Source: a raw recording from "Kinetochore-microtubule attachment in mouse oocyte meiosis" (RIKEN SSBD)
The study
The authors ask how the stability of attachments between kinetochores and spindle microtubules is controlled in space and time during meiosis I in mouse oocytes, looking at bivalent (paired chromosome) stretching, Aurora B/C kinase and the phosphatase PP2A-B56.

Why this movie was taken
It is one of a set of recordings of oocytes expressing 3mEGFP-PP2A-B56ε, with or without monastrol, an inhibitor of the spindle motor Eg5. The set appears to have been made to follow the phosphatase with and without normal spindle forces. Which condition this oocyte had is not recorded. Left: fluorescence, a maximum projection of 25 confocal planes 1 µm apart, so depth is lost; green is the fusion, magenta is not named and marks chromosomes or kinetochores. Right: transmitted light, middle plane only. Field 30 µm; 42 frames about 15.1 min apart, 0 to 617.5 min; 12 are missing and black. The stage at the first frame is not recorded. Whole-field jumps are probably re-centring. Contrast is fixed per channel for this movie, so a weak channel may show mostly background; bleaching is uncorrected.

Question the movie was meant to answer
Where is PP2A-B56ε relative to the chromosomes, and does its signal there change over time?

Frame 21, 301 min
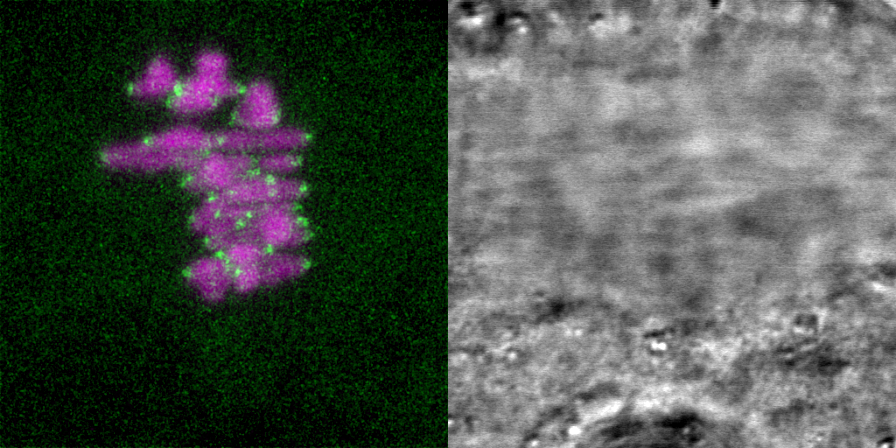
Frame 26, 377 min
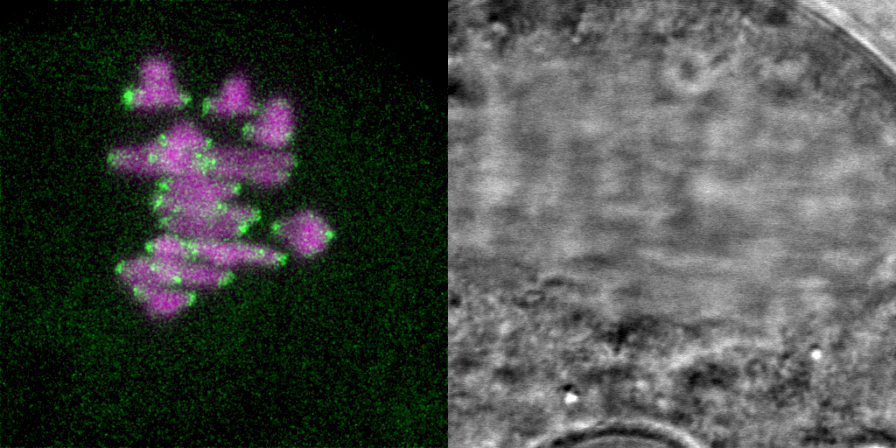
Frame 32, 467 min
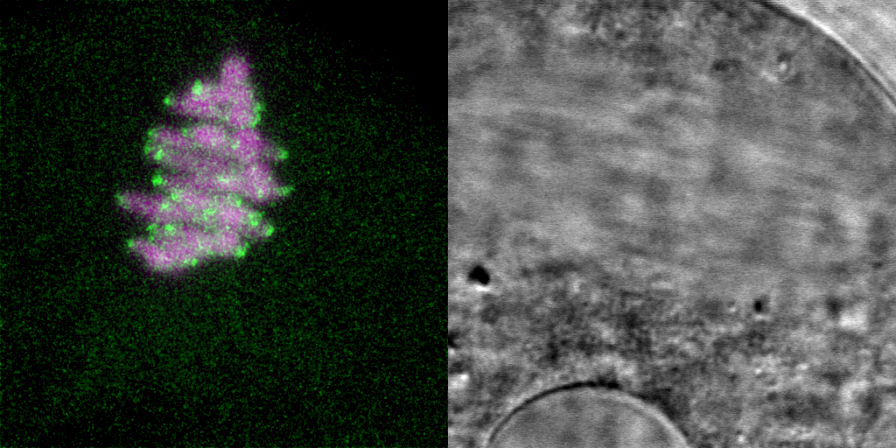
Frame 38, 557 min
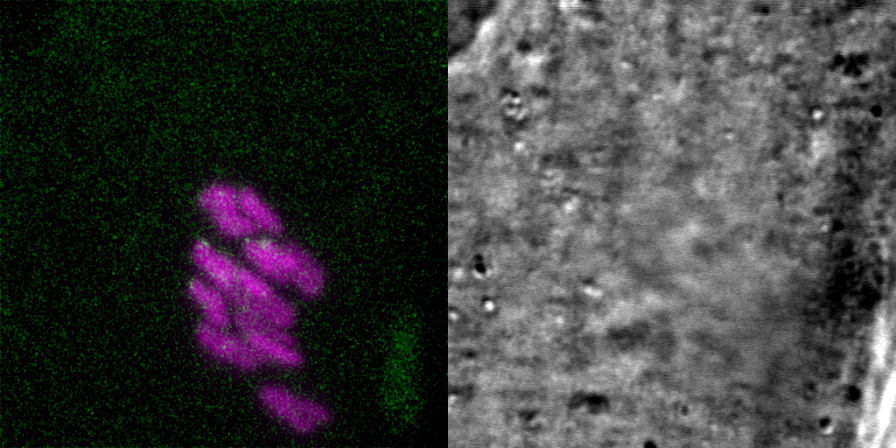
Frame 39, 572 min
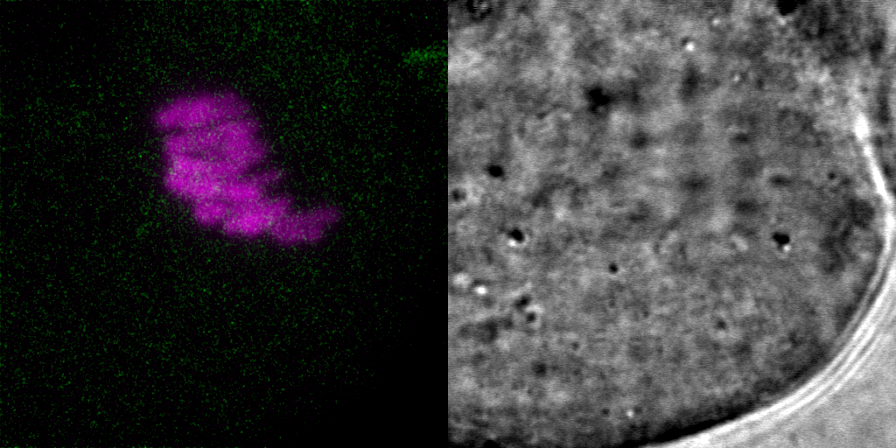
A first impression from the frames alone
A second, chromatin-wide PP2A-B56ε pool appears hours after the tip foci and collapses with anaphase. Seen: foci are clear by 211-226 min while bivalent bodies carry little fusion signal. From about 301 min the bodies stand out from the cytoplasm, rise strongly to about 422 min, stay high to 527 min, and have lost most of it by 557 min. The chromatin marker does not rise in parallel, and chromatin is still bright at 557-587 min when the coat is gone, so simple bleed-through is unlikely. Known: B56 is usually described at kinetochores through BubR1 and at centromeres through Sgo2. Inference: a late, cell-cycle-dependent receptor along the arms, or spill-over of overexpressed fusion once tip sites are occupied. A pool on the arms would matter because arm cohesin must be cleaved at anaphase I.

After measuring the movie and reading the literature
Tagged phosphatase coats meiotic chromosomes late, then leaves
In three of four mouse eggs filmed, a tagged phosphatase first gathered at the points where chromosomes attach to the spindle and later also over the chromosome bodies, and in both eggs that divided it left both places around the time the chromosome pairs separated.

The tests that would identify the cause cannot be run here: EGFP alone, dose series, BubR1- or Sgo2-binding mutants, endogenous staining, single planes. What follows is a pattern, not a mechanism.

In 3 of 4 oocytes the PP2A-B56epsilon fusion appears first at the bivalent ends and later over the chromosome bodies. In the main oocyte body signal climbs from 3 units above cytoplasm at 151 min to 76 at 422 min, then falls from 53 at 527 min to 8 at 557 min, while the chromatin marker drifts down and equally distant off-chromatin pixels stay at 2-7. Isolated lobes and the stray bivalent read 61-63 against 14-18 around them. L9 repeats the order and the loss; L17, which does not divide, gains a weaker coat and keeps it to 557 min. L3, delayed and clumped, has none: a count against generality, though also evidence against bleed-through. Condition labels are inferred from behaviour.

Several measurements limit this. Body signal declines with distance from foci, so haloes add something. Green correlates only modestly with chromatin and is narrower than it in late L17 and in L9 near meiosis II, so 'whole chromatin' is safe for the main oocyte only. Slight clipping of green may exaggerate the lag behind foci of about 90-105 min. The maximum projection could inflate the signal as the plate tightens, but the identically projected chromatin channel does not rise.

The loss is shared with foci, so it is a general release, seen in 2 of 2 dividing oocytes. In one frame of L9, with homologues just apart, about 84% of the per-chromatin coat remains, although integrated green is already down 21%. This hints that intact bivalents are not needed; one frame cannot establish it, and it gives no support to a role in arm-cohesin cleavage. L17's decline at 602 min came without anaphase.

The nearest opened paper, PMC5457479, has PP2A-associated Sgo2 on bivalent arms early and lost between 4 and 8 h, the opposite trend. In human cells Cdk1 promotes B56 binding to the chromatin scaffold RepoMan and anaphase reverses it (PMC4703885), a plausible class of receptor. Spill-over of excess fusion remains a serious rival: L9's steady cytoplasm argues against it, but projected, bleaching cytoplasm is a weak dose measure.

The source abstract reports progressive, Cdk1-timed recruitment to kinetochores only. Its full text was not accessible, and its Figure 4A may show the coat. What is left as new is the late rise over chromosome bodies and its shared loss around anaphase, for an expressed fusion in this small set.

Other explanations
1. Spill-over of overexpressed fusion as kinetochore sites fill (0.3; can coexist). For: triple-tagged expressed protein, coat follows foci, strongest in the oocyte with the brighter early cytoplasm relative to its scale. Against: in L9 the coat rises about 15-fold per chromatin with cytoplasm steady at 14-17, and in main cytoplasm falls. Weakness: the cytoplasm ring is a projection maximum with uncorrected bleaching, so it is a poor dose measure.

2. Sgo2-bound PP2A on arms (0.12). For: arm Sgo2 carries PP2A in these cells (PMC5457479), B56epsilon has the Sgo2-binding motif (PMC6398977), and the green profile is narrower than chromatin in L17 frame 36 and L9 frame 42. Against: arm Sgo2 is cleared between 4 and 8 h after nuclear breakdown, while this coat grows.

3. Nonspecific EGFP sticking to compact chromatin (0.1). Against: lost while chromatin is still compact, absent in L3. No EGFP-alone control.

4. Foci haloes, undetected foci or projection alone (0.06). For: the gradient with distance from foci. Against: isolated lobes, equal-distance off-chromatin control.

5. Bleed-through (0.01) or darker cytoplasm only (0.02). Against: marker does not rise with green; L3 has bright chromatin and no coat; absolute green median rises from 56 to 117.

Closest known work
Nearest: PMC5457479 (opened, passages). Same cell; Sgo2 on bivalent arms, a pool associated with PP2A, is lost during meiosis I. Differs: early-high and late-low, opposite to the coat; the passages do not image B56epsilon. What is left as new: a late rise of B56epsilon fusion over bivalent bodies, after the foci, and its loss around anaphase.
PMC4703885 (opened, passages): human mitosis; Cdk1 promotes B56 binding to RepoMan, maximal in prometaphase, falling in anaphase. Same direction at exit; different cell, and biochemistry rather than a slow coating.
PMC7072534 (opened, passages): review of B56 in mouse oocytes; kinetochore and centromere pools, no late arm pool in the passages read.
PMC6398977 (opened, passages): B56 isoforms at centromere or kinetochore; alpha and epsilon carry the Sgo2-binding motif.
PMC3816256 (opened, passages): PP2A-C and Sgo2 at kinetochores in metaphase I spreads.
PMC5612927 (opened, passages): Sgo2 at centromere and pericentromere.
PMC12871464 (opened, passages): Sgo2 along arms in hybrid oocytes, centromeric in controls.
PMC12357305 (not opened): PP2A-B56 review.

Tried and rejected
Tested and rejected as sole causes: bleed-through, blur from foci, falling-cytoplasm contrast and repeated frames. An adaptive focus threshold was replaced by a fixed one with an off-chromatin control. In early frames the fixed threshold counts noise as foci (88 in main at 60 min), so focus counts are not used, and early top-25 values include noise peaks. L3 focus counts are meaningless at its high cytoplasm; only its body signal is used. L9 after 500 min was restricted to chromosomes in the egg by local background. Width profiles cannot separate axis from whole chromatin where chromosomes overlap. Projection: a maximum over 25 planes is raised by thickness and overlap, and the main plate shrinks from 27,360 to 20,764 px between 151 and 452 min; but the chromatin channel, projected the same way, does not rise, and isolated lobes show the coat, so projection alone is an unlikely source of the time course, though it can inflate its size. KIF4A as a receptor was considered but could not be searched. Withdrawn from my first draft: 'whole chromatin' as a general statement, and any strong claim about outlasting homologue separation.

